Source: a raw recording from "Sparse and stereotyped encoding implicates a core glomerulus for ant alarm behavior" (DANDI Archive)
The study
The authors image calcium in the antennal lobe, the brain's first smell centre, of living clonal raider ants (Ooceraea biroi) while giving alarm pheromones, general odorants or paraffin oil (negative control). They ask how alarm pheromones are represented across glomeruli and how alike this is between individuals.

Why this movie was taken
It is one of many odour trials in many ants, from the unilateral alarm pheromone set; it was not chosen for what it shows and may be uneventful. A worker 97-104 days into adulthood expresses GCaMP6s in olfactory sensory neurons (ObirOrco-QF2, 15xQUAS-GCaMP6s; the line also carries ie1-DsRed). Their axons end in the glomeruli, which brighten as calcium rises. 3% 6-methyl-5-hepten-2-one is given from 2.3 to 7.3 s. Two-photon imaging of the right lobe, one volume about every 1.2 s, 0 to 47.18 s, 40 frames; 0.385 µm per pixel. Up is lateral and right anterior, unless rotated or mirrored. Left: fluorescence, maximum projection of 8 of 33 planes (35-140 µm deep, 15 µm apart), dim planes brightened. Right: largest rise among the planes over the first two volumes, black 0% or less, white +150%; falls are not shown. Projection hides depth. Sideways shifts were cancelled, but tissue movement or depth drift can leave speckle, patches or bright edges; bleaching is uncorrected.

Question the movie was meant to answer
Does fluorescence in the lobe change around the odour, and if so where, when and for how long?

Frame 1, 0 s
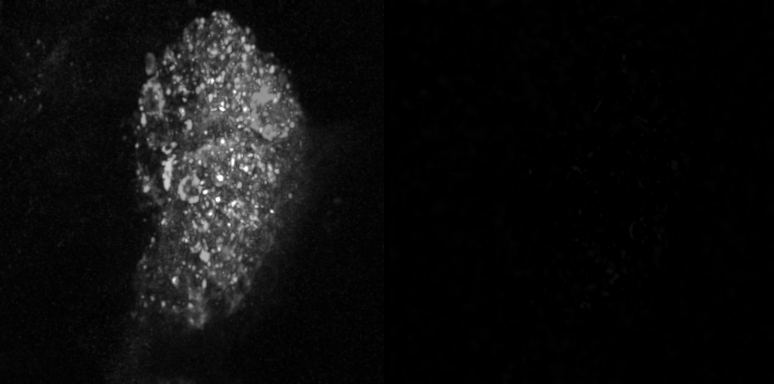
Olfactory sensory neurons in the ant's antenna send their axons into the antennal lobe, where the terminals sort into hundreds of glomeruli in this species. In insects, neurons using the same odorant receptor generally converge on the same glomerulus, so an odour becomes a spatial pattern of active glomeruli. Odour binding to a receptor-Orco channel depolarises the neuron, spikes reach the terminals, and calcium enters to drive transmitter release onto projection and local neurons. Because GCaMP6s is expressed through Orco, it reports this sensory input, not the output of the lobe. The 6-methyl-5-hepten-2-one, an alarm compound in some other ants, arrives at 2.3 s and will test whether it recruits few or many glomeruli.

The lobe is now in its pre-odour state. The sensory terminals already glow with resting GCaMP6s signal, outlining an elongated, densely packed neuropil with bright puncta, a few ring-shaped profiles and a larger, more even patch near the anterior edge. The rings are probably glomeruli with terminals concentrated in their outer shell. Uneven brightness reflects indicator level and depth as well as calcium, so it does not reveal activity. The change map is almost black, as expected when these volumes define the baseline; its faint slivers are probably slight tissue movement.

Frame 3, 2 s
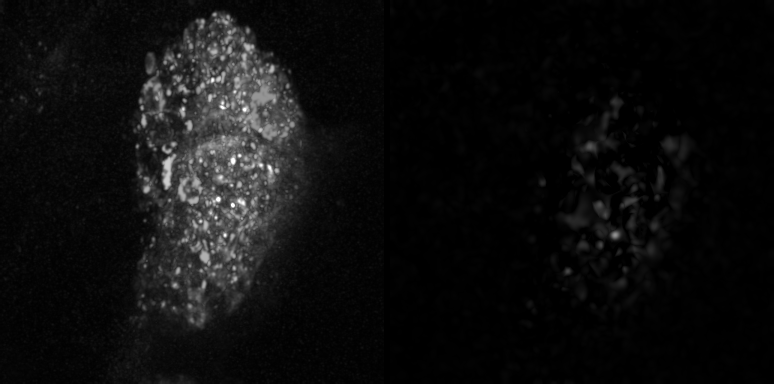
The middle of the lobe has shifted right around odour onset, and the sensory terminals do not yet show a convincing calcium response. After two almost unchanged volumes, small bright spots, slivers and crescents of apparent rise appear abruptly through the central and medial neuropil, next to areas with none. In the same region, some resting puncta vanish, others appear and a curved boundary between glomerular territories becomes clearer, while the lateral tip and the posterior ring-shaped profiles stay nearly the same. Calcium entry should brighten terminals within a glomerulus without rearranging them, so the main cause is probably brain movement that brings different terminals into some imaging planes.

The ant may have moved spontaneously or in reaction to the stimulus; this single event cannot tell which. A few rounder, brighter spots could hide early odour-driven calcium, since this volume falls close to the 2.3 s onset. A true response should persist and fill whole glomeruli during the odour.

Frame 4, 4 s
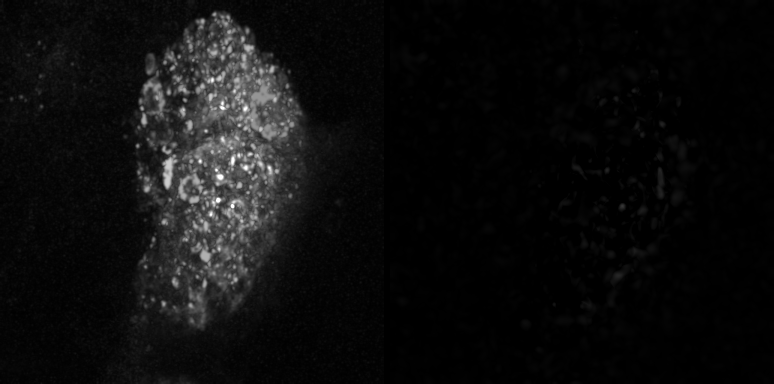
The middle of the lobe has largely settled back to its pre-odour arrangement, and the sensory terminals show no convincing calcium response more than a second after odour onset. Most of the spots and crescents of apparent rise have gone while the odour is still on, and puncta in the central neuropil have rearranged again. This supports the earlier reading of a brief brain movement: tissue slid out of the imaging planes and mostly returned. A very brief calcium response is less likely, because GCaMP6s usually fades over a second or more and would not reshuffle terminals.

The faint slivers and one small spot that remain probably mark incomplete return, since they trace edges rather than filling glomeruli. The larger even patch near the anterior edge and the ring-shaped profiles keep their resting brightness. The 6-methyl-5-hepten-2-one may have reached the antenna late, recruited only glomeruli between the displayed planes, or activated these neurons too weakly to detect.

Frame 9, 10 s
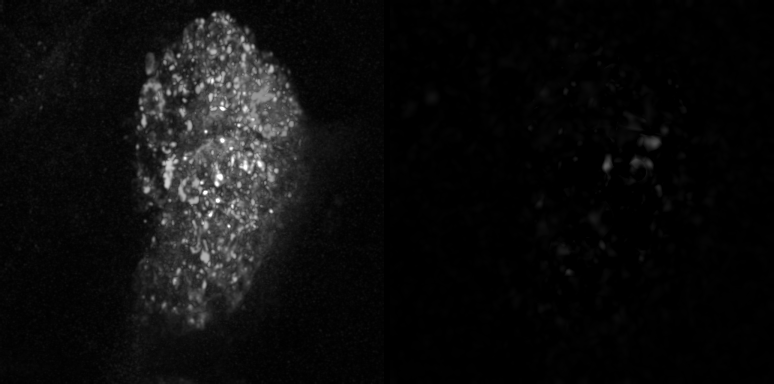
Sensory terminals at one site in the anterior-central lobe are beginning to brighten, probably the first calcium response to the odour. The brain moved again at 5 to 6 s, when scattered specks and a band along the medial-anterior margin came and went, tracing edges as the earlier shift did, so the lobe had not really settled at 4 s.

From about 7 s, near odour end, most of that speckle is gone, but a few small foci persist medial to the even patch, and a partial ring joins them by 10 s. At the ring's site, a patch about 10 µm across, fluorescence climbs to about 13% above its starting level while the lobe as a whole dims by about 5%. Such steady growth in a fixed place fits calcium building in the terminals of one glomerulus. A start some 5 s after the nominal odour onset is plausible, because the clear response to 4-methyl-3-hexanol in another trial of this ant also begins at 6 to 7 s. The bright posterior bar has become ragged, so slow depth drift could still produce the smaller foci. Most of the lobe shows no rise, which argues against broad recruitment.

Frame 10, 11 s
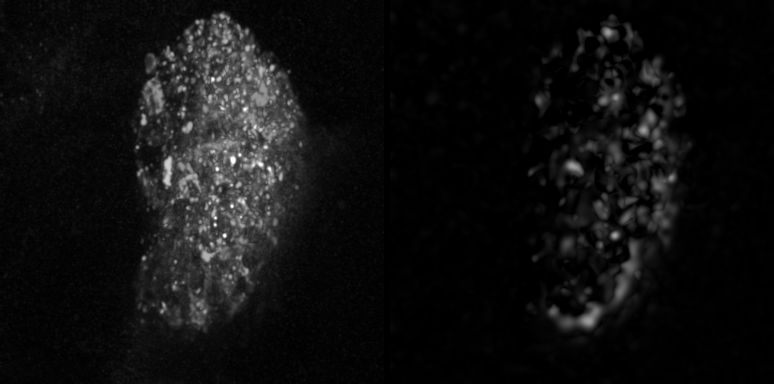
The lobe has shifted abruptly again, about 4 s after the odour ended, and this is the most widespread disturbance so far. Within one volume, apparent rises appear from the lateral tip to the medial end as specks, crescents and a continuous band along the medial-anterior margin. That band follows the edge of the neuropil, as at 5 to 6 s, so it probably marks tissue moving into previously dim space. Meanwhile central puncta rearrange, the curved boundary between territories sharpens and the ragged posterior bar becomes compact. Synchronous calcium entry across many glomeruli would brighten them in place, so brain movement, perhaps from the ant moving its body or muscles in its head, explains this better.

The foci in the anterior-central neuropil can no longer be picked out, and parts of their sites are now dark. The terminals that were brightening have probably been carried out of the imaged planes, so their loss does not show that their calcium has fallen. The response there cannot be followed while the lobe stays displaced.

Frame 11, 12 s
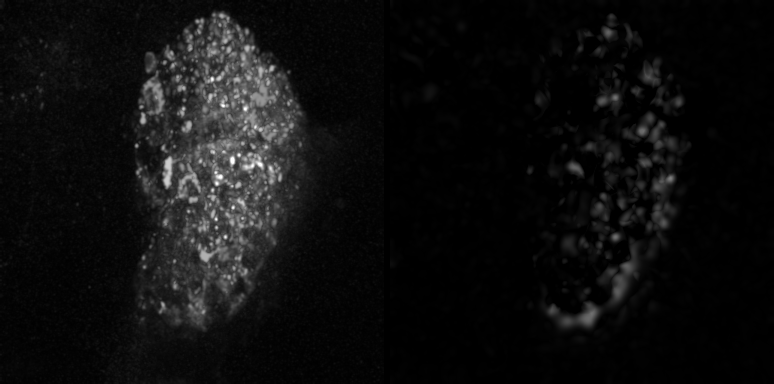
The lobe has come only part of the way back from the 11 s shift, and the sensory terminals give no clear sign of an odour response while it remains displaced. Apparent rises have weakened almost everywhere, most completely in the posterior half, where the ring-shaped profiles again show clear outlines. That recovery of structure suggests the tissue has moved back towards its earlier depth there. The anterior half and the medial-anterior margin keep many of the same spots, crescents and edge band, only dimmer, so this side probably remains displaced. Uneven recovery would fit soft tissue that tilts or deforms rather than moving as one block.

Fading in place could also be calcium falling in terminals, and a few rounded spots in the anterior neuropil allow that. However, they fade alongside the edge band, and all appeared together in the 11 s shift, so shared movement remains the simpler explanation.

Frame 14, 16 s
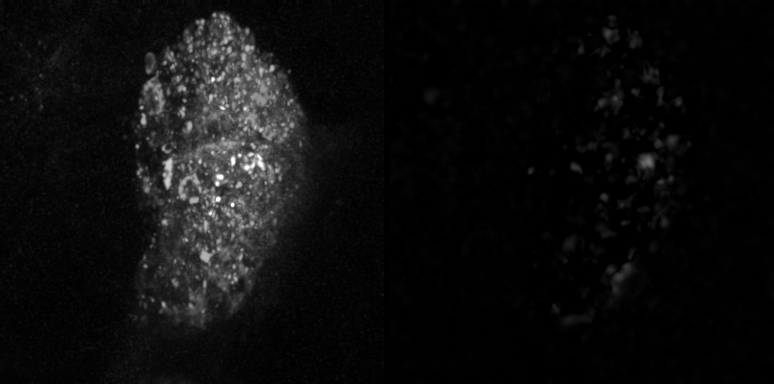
The lobe held its displaced position until about 15 s, then moved most of the way back within one volume, bringing the brightened anterior-central terminals into view again. Apparent rises stay nearly level from 12 to 15 s, with slight strengthening at 13 s. At 16 s spots, crescents and the medial-anterior edge band collapse together as central puncta rearrange and the curved boundary between territories changes. Calcium clearing from terminals would not reshape structure or fade together with a tissue edge, so the hold and release fit a postural or muscular shift in the ant.

One compact focus goes against this trend, brightening medial to the even patch over a cluster of bright puncta. It lies where the partial ring was forming at 10 s, and is now about 22% above its starting level, more than before the shift, while the lobe overall is dimmer. Continued calcium accumulation in one glomerulus during the displaced period, about 8 s after the odour ended, explains this better than bright structure merely re-entering the planes, although the lobe has not returned exactly to its earlier position.

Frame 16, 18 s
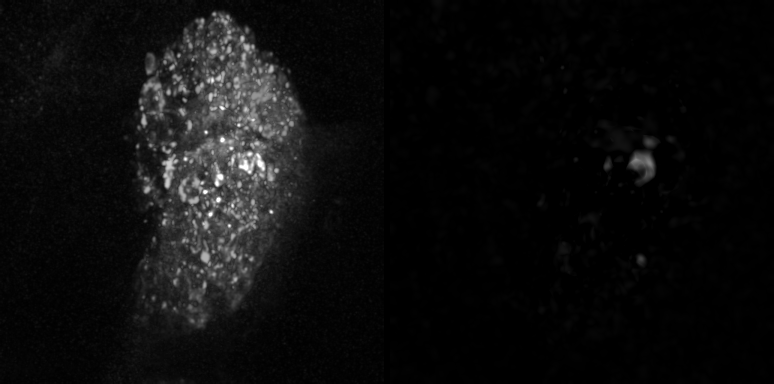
Sensory terminals in one glomerulus-sized patch of the anterior-central neuropil now brighten strongly, most likely a calcium response to the odour. While the movement-related specks and medial-anterior edge band fade almost completely by 17 s, this patch enlarges and strengthens, then stands at 18 s as a thick crescent about 11 µm across, over a cluster of bright puncta. Its fluorescence is about 43% above the starting level while the rest of the lobe is about 7% below. The crescent could reflect terminals concentrated in the outer shell.

The lobe is now in nearly the same position as at 10 s, with the posterior bar ragged again, yet this patch is far brighter than it was then. Position alone would not readily do that. The growth therefore continues the rise that began near odour end and was hidden by the 11 s shift. A peak about 10 s after the odour is slow for a 5 s pulse, so lingering odour or prolonged firing probably feeds it.

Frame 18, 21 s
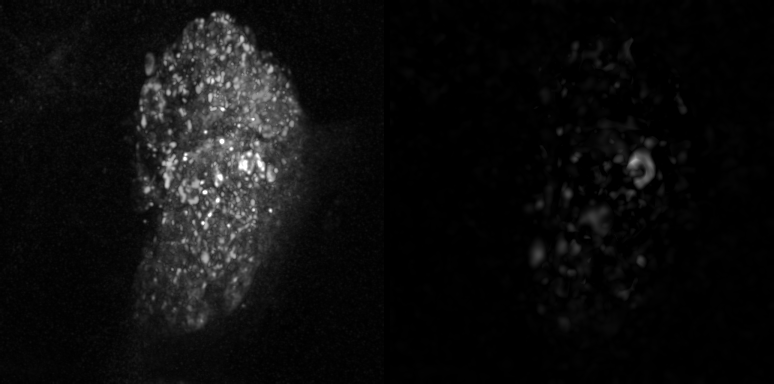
The terminals in the anterior-central glomerulus keep their raised signal to 21 s, while the rest of the lobe slowly drifts. The patch hardly brightens further; its thick crescent thins and opens into a nearly complete ring, about 14 by 10 µm, around a darker core. A glomerulus with active terminals in its shell would look like this, though a core that was already bright would also show little rise. Another trial of the same odour in this ant raises a ring in the same place and still more strongly, which favours a reproducible glomerular response over a chance displacement; the drift can still alter the ring's shape.

Elsewhere, weak specks spread through the central and medial neuropil and reach the lateral tip, strengthening over two volumes rather than appearing at once. A diffuse central patch and an oval one at the posterior-medial margin also grow. These are smoother than the earlier edge-like slivers, so weak calcium in a few glomeruli is possible. However, puncta rearrange as they appear, about 12 to 14 s after odour end, so slow depth drift is more likely.

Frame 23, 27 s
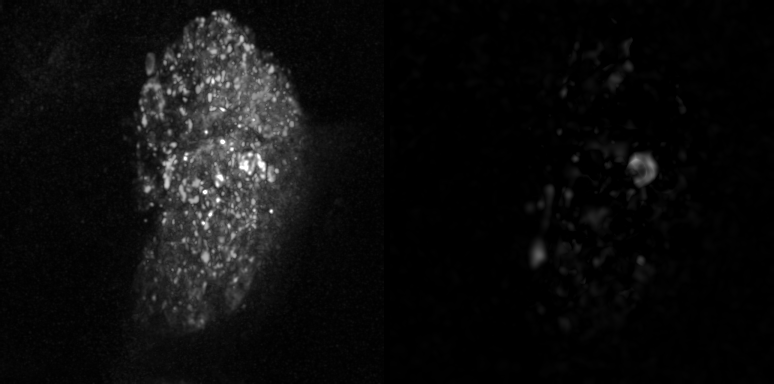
The lobe has largely stopped drifting, and the terminals of the anterior-central glomerulus stay bright, without decay, nearly 20 s after odour end. Their fluorescence holds at about 43 to 45% above the start. The ring's dark core partly fills by 25 to 27 s, leaving a more even, rounded patch. GCaMP6s alone should fade within seconds once calcium falls, so this plateau implies calcium that stays high, through lingering odour or continued firing. Long responses are usual here: the strongest glomerulus driven by 4-methyl-3-hexanol in this ant takes about 15 s to fall by half after that odour. In flies, calcium in some olfactory sensory terminals also outlasts the odour, though it returned to baseline within 20 s [PMC5960692].

The oval at the posterior-medial margin also persists and strengthens slightly, while a thin streak emerges from 22 s and then follows the posterior edge beside it. Its course along the border suggests displaced tissue. Other weak specks, including the central patch, rise and fall without a trend, so the spread noted at 21 s did not develop into broader recruitment.

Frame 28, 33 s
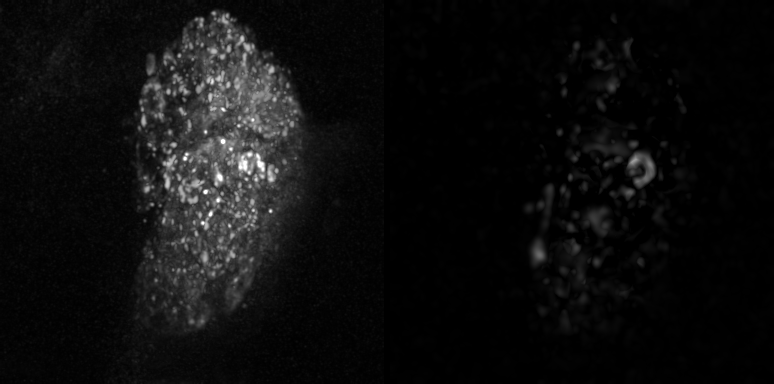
The terminals of the anterior-central glomerulus keep their raised signal about 25 s after odour end without clear decay, while the lobe creeps slowly again. The patch reopens into a ring by 28 s and then barely changes, with a dark, off-centre core and the brightest arc on its anterior side. Small depth changes can fill or open the core, but they leave the total rise almost unchanged at about 40%, so calcium held high in the shell of one glomerulus remains the better explanation.

The oval and streak along the posterior-medial margin also hold nearly steady, which for these border features points to a lasting offset of the tissue. Around them, small specks, arcs and a faint band lateral to the ring gradually multiply while some central puncta change shape. Their scattered, fragmentary outlines suggest slow drift, perhaps as the tissue relaxes, rather than late recruitment of glomeruli.

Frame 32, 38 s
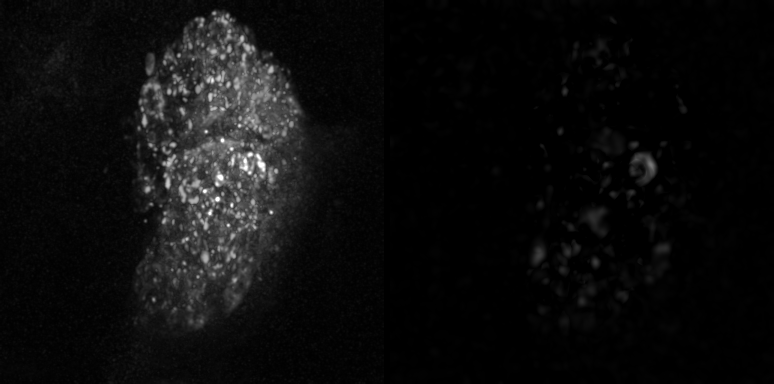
The lobe held almost still until 36 s, then shifted abruptly by 38 s, which separates signals that depend on tissue position from those that survive it. In that one volume the streak along the posterior-medial border nearly vanishes, the oval beside it dims and the lateral specks fade. Meanwhile central puncta rearrange and the curved boundary between territories sharpens. Their joint loss confirms that the streak, and probably much of the oval, came from displaced tissue.

The ring in the anterior-central terminals survives: its core partly fills and its rise drops only from about 34% to 30%. The diffuse central patch also stays in place. Survival fits sustained calcium in the ring's glomerulus, with the small dip and reshaping set by position. A slow decline had already begun by 36 s, about 29 s after odour end, as if calcium were starting to clear. A weak patch strengthens at the anterior-medial margin during the shift, so it is probably displacement.

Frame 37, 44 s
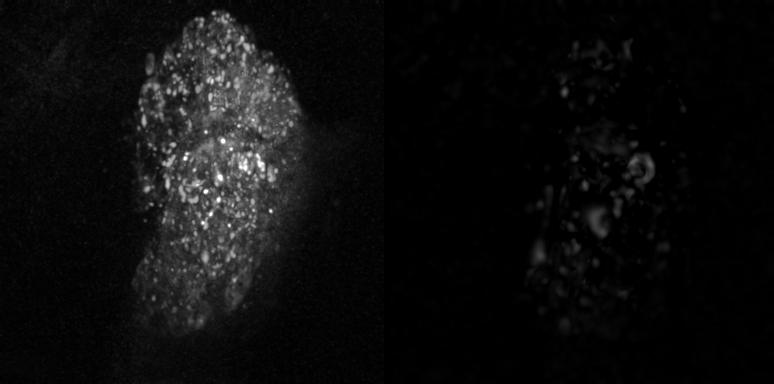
The 38 s shift reverses only gradually, while calcium in the anterior-central terminals slowly declines. At 39 s the streak along the posterior border partly returns, its neighbouring oval recovers slightly and the patch at the anterior-medial margin fades; the lobe then creeps back towards its 36 s arrangement by 44 s. This reversal supports displacement for the streak and the anterior-medial patch.

The ring reopens around its dark core at 39 s and regains its brightness of just before the shift, about 35% above the start, then falls to about 27% by 44 s. A brief dip that reverses is positional, but the slower fall continues as the tissue returns to place, so it probably reflects calcium clearing from the glomerulus about 37 s after odour end.

The diffuse central patch dims at 39 s, then grows from 40 s into a smooth crescent at 42 to 44 s. Gradual growth could be calcium in one glomerulus, probably spontaneous this late. However, lateral-tip specks and fragments medial to the ring strengthen alongside it, so renewed drift is likelier.

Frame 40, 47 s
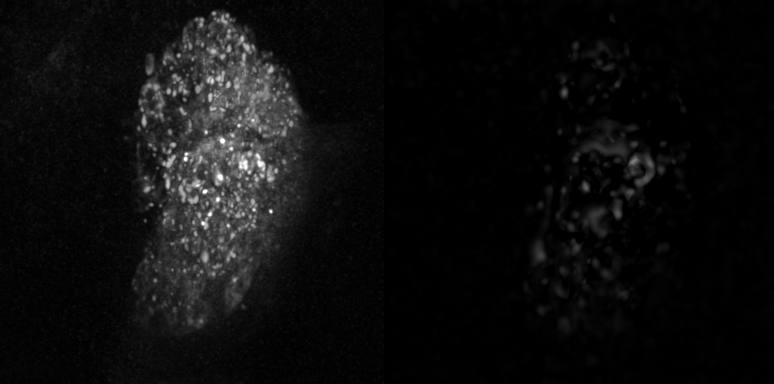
The anterior-central glomerulus ends the recording still raised, almost 40 s after odour end, while the lobe creeps slightly. Its ring keeps its shape and dark core at about 25% above the start, down from a plateau of about 43%, a slow decay that most likely closes a response to the odour. The central crescent stops growing and becomes dimmer and more diffuse, so its rise was modest and gives little support for a spontaneous calcium event. The posterior-medial oval and streak barely change.

The clearest new change is a diffuse band lateral to the ring, which strengthens, weakens, then returns at 47 s as a wavy strip. It lies along the curved boundary between glomerular territories, where a small depth change could exchange dim and bright neuropil, so displacement is likelier than calcium.

Across this trial, 6-methyl-5-hepten-2-one probably drove one glomerulus in the displayed planes and evoked no broad response. That fits the sparse coding of other alarm pheromones in this ant [PMC11265976]. Weak input masked by movement, or responses between these planes, remain possible.

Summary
Olfactory sensory neurons carry odour signals from the antenna into the glomeruli, where spikes admit calcium and GCaMP6s in their terminals brightens. In this trial one glomerulus-sized site in the anterior-central lobe probably responded, against a background of brain movement. Its terminals began to brighten at about 7 to 10 s, near odour end, and were hidden by a lobe-wide shift from 11 to 15 s. They reached about 43% above their starting level by 18 s as a crescent, then a ring, held that level to about 33 s and declined to about 25% by 47 s. The lobe shifted around odour onset (2.3 s), at 5 to 6 s and most widely at 11 s, largely returned by 16 to 17 s, then drifted slowly, with a partly reversed shift at 38 s. The even patch near the anterior edge lost its distinct outline from 11 s and faded slowly, and the posterior bar and ring-shaped profiles faded or broke up by 33 s, through depth offset, bleaching or both.

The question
Yes, probably, at one site. Fluorescence rose in a single glomerulus-sized patch in the anterior-central lobe, from near odour end, with a plateau from about 18 to 33 s and incomplete decay by 47 s. At 18 s the lobe lay almost as it did at 10 s, yet the site was about 30 percentage points brighter, so position alone does not explain it. A second trial of this odour in the same ant and one trial in each of two other ants show a late, lasting rise at a corresponding place. An isopropanol trial in another ant shows little there. In this ant, 4-methyl-3-hexanol instead drove the even patch and a few other sites, with no lasting rise at the ring. That response also began at 6 to 7 s and decayed slowly, so late onset and long duration do not argue against calcium. The other changes, including the widespread rise at 11 s and the posterior-medial streak, follow movement. No broad recruitment occurred in the displayed planes. Activity between planes, falls, which the map omits, and a paraffin oil trial in this ant remain unchecked.

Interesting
1. One glomerulus stayed active for about 40 s after a 5 s odour. Lingering odour at the antenna or prolonged firing of its neurons could do this. I am fairly confident of the calcium rise, but not of why it lasts. Recording odour concentration at the antenna, and spikes from the sensory neurons, would separate these.

2. The lobe moved in bouts, the first around odour onset and a large one about 4 s after odour end. The ant may have been reacting to the odour, or moving spontaneously. I am fairly sure of the movement but not its cause. Filming the antennae, legs and mouthparts across odour and oil trials would test this.

3. Resting signal is concentrated in bright puncta and ring-shaped profiles. The puncta could be large axonal swellings or, in a worker about 100 days old, indicator aggregates; the rings could be glomerular shells. I am sure of the pattern, not its identity. Synaptic staining, electron microscopy and comparison with young workers would help.

